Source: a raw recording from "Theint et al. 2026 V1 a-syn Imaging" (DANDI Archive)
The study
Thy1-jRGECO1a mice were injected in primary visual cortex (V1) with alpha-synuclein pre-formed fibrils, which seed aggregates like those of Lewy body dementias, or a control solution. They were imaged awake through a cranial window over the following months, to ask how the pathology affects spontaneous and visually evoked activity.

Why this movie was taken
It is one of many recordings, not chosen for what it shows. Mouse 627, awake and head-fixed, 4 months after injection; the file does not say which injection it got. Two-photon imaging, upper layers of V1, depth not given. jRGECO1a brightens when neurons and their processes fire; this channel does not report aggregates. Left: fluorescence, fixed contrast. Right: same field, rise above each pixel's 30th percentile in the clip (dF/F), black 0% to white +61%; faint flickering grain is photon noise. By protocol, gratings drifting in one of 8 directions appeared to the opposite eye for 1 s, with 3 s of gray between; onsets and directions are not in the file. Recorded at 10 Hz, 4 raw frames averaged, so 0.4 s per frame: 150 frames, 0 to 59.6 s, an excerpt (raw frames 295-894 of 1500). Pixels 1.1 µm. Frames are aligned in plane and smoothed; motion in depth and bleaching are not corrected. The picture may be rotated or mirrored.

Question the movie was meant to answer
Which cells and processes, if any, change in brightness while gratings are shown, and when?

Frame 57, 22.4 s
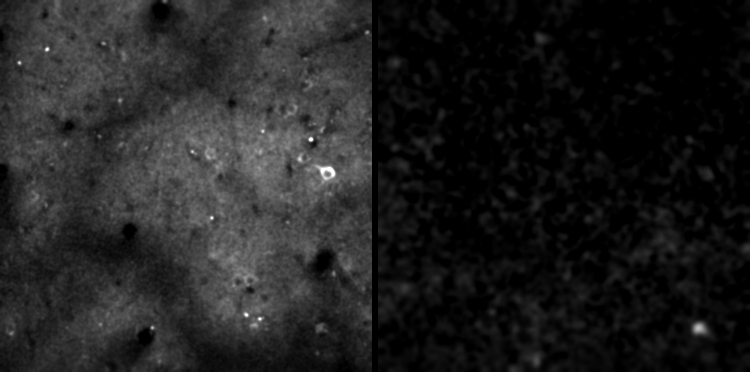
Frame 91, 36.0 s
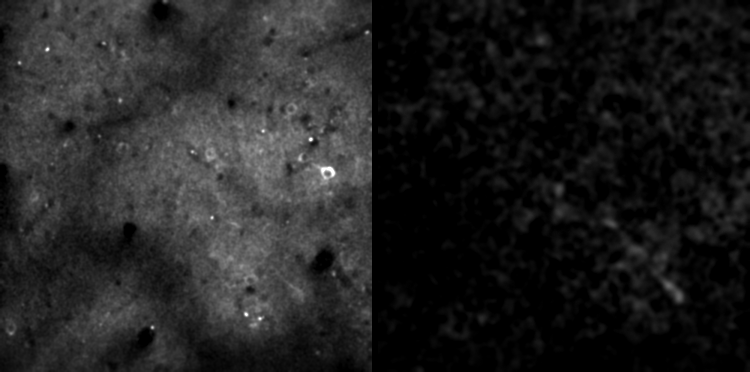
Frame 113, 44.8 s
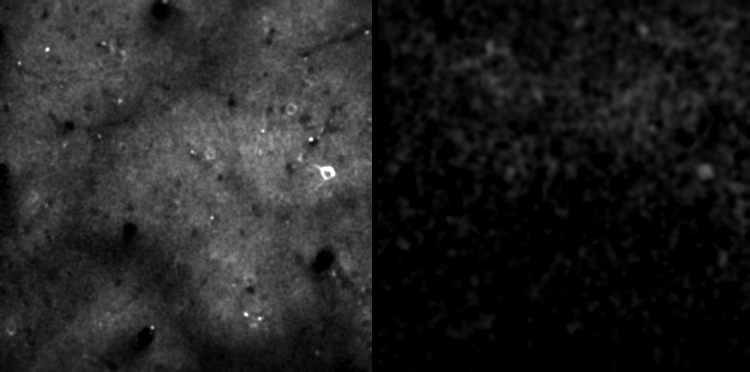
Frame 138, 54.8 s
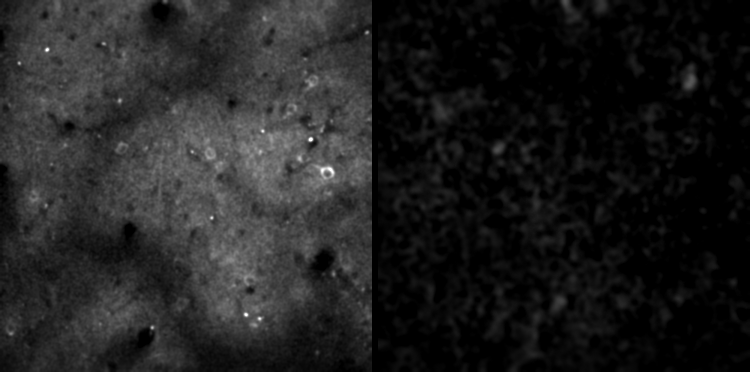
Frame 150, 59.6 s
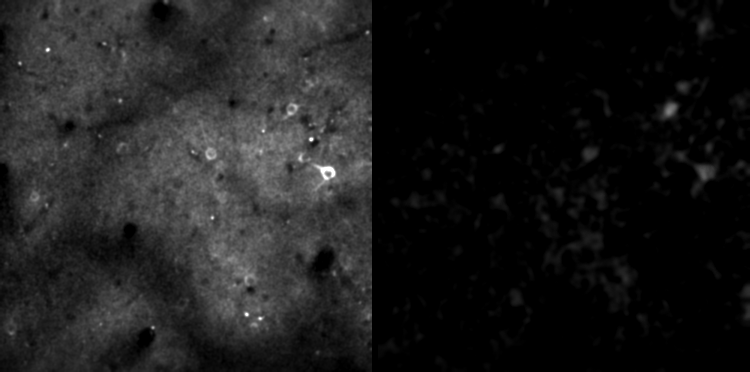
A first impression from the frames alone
Three well-separated elements flare together off the grating beat at 25.2 s and again at 57.6 s. At both times the same three elements are among the brightest in dF/F, although they lie far apart. Both frames fall between broad rises, 1.2-1.6 s before the next one, so the shared grating-locked drive is not the obvious cause. The brightest neuron joins at 25.2 s but not at 57.6 s, so the group does not include everything nearby. This could be a recurring co-active ensemble, an anticipatory or arousal-linked group, or a response set by stimulus order. The same elements also appear separately (round cell at 15.2 s, structure beside the neuron at 6.8, 19.2 and 35.2 s), so they are not one structure brought in by a single plane.

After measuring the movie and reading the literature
Three brain cells flare together twice, probably coincidence
Three separate spots of active mouse visual cortex really do light up together twice in a one-minute clip, but with 17 spots to choose from, a match this good turns up by chance in about two of every three shuffled recordings, so no lasting group of three is shown.

Three elements in the visual cortex of an awake mouse flare together 2 times in 150 frames of one clip, near 25 s and at 57.6 s. This is seen and real: a structure below the brightest neuron rises 75% and 47%, an element at the top edge 61% and 58%, a round cell 20% and 29%, all above noise. Their shapes, with fine processes on two of them, indicate neurons.

That they form a group is not supported. Because the trio was chosen for being striking, it must be compared with the best trio that chance offers. It ranks first of 680 trios of 17 measured spots, yet shifted traces give one at least as good in 68% of runs, 66% with the grating beat kept, and 44-60% when only off-beat frames count. Away from the two events the top element is unrelated to the structure below the neuron (r -0.09). An apparent third coincidence, near 18.8 s, is a window effect.

Several results point the other way. Alone, the trio is unlikely (p 0.002 to 0.032); scored on three or five moments it falls just short of the 95% limit. The field has excess coactivity by variance. The structure and the round cell coincide in 5 of 8 events of the structure, including 19.2 and 35.2 s, where the reader thought it acted apart, but their correlation of 0.51 is at the chance limit for the best of 136 pairs (0.52-0.54). Planted strong trios were found in 20 of 20 runs, so only a weak group could be missed.

The interval near 32.6 s suggested a repeated grating direction, but population patterns show no such repeat once the beat is removed. Movement is not wholly excluded: static points at frames 64 and 145 share a weak pattern (0.27) and frame 63 is slightly less sharp, though both changes are of ordinary size.

Processing: averaging to 0.4 s can hide lags below one frame and so make near-coincidences look simultaneous; a single plane cannot show depth movement; the excerpt covers 60 of 150 s, so only two events are available. The dF/F display did not create the flares, which are in the fluorescence panel too.

Cause is untested, since stimulus and behaviour logs are missing. The source paper could not be opened. Coactive V1 ensembles are described in PMC8376248; nothing new is established beyond it. The full recording with logs would decide.

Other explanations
1. A real co-active set, or shared arousal or movement drive. For: the points listed against chance; S-R r 0.51. Against: every family-wise test; S-R itself sits at the edge of what the best of 136 pairs reaches by shifting (95th percentile 0.52, beat-kept 0.54). Cause untestable without behaviour. About 22%.

2. Recurring grating direction (8 x 4 s = 32 s; events 32.4-32.8 s apart; cell 221,197 fires at 27.2 and 58.8 s). For: those intervals, and weak local bumps at lag 80-81 before beat removal (field 0.054; S,R,T,C 0.12). Against: no peak at 78-84 frames after beat removal (-0.05 to -0.08), and frames 64 and 145 are not among each other's best matches. Order and onsets are not in the file. About 11%.

3. Plane shift or movement. For: with active cells masked, sharpness at frame 63 is low (z -2.1, 7% of frames as low) and the pattern of 60 static points at frames 64 and 145 correlates 0.27, above the 95th percentile (0.17) for that lag (63 v 145: 0.17). Against: those points change by ordinary amounts (ranks 65, 83 and 47% at frames 63, 64, 145); masked sharpness is normal at frame 145 (z 0.1; unmasked it was -2.1); no correlation of S, R, T with sharpness (-0.08, 0.07, 0.02). Processes of S and T light with them. About 5%; a small movement accompanying neuronal firing is not excluded.

4. Anticipation: the lead over the measured broad rise differs (about 2 and 1.2 s), and all three fire at other phases. About 2%.

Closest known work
Nearest opened: PMC8376248 (passages). Ensembles of co-active layer 2/3 cells in awake mouse visual cortex, spontaneous and evoked, tested against circularly shifted traces. Same: recurrent coactive sets in visual cortex. Differs: 5-min sessions and many events per ensemble, no synuclein model; this clip has two events. What is left as new: nothing established.
PMC8643497 (opened, passages): fibril-seeded mice have raised pairwise correlations in somatosensory cortex during whisking, not when stationary. Same: fibril model, awake two-photon, shifted-trace comparison. Differs: area, striatal injection; the injection here is unknown.
PMC4338011 (opened, passages): pairwise correlations and triplet information in mouse V1 with gratings, awake and anaesthetised. Differs: question and indicator.
PMC10346858 (not opened, abstract): V1 ensembles after learning.

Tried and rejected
The 32-s stimulus repeat, my first idea: no lag-80 peak after beat removal; the same kind of analysis finds the visible 10-frame beat (field correlation 0.177 at lag 10). Plane shift: puncta, sharpness, then masked sharpness and 60 static points. Duplicate frames: none. Matching the field in other mouse-627 movies: failed. Third coincidence: a window effect. Off-beat-only and planted-event tests: a check. Two cell lists (17 chosen by eye, 24 automatic) and fixed thresholds limit all p values.

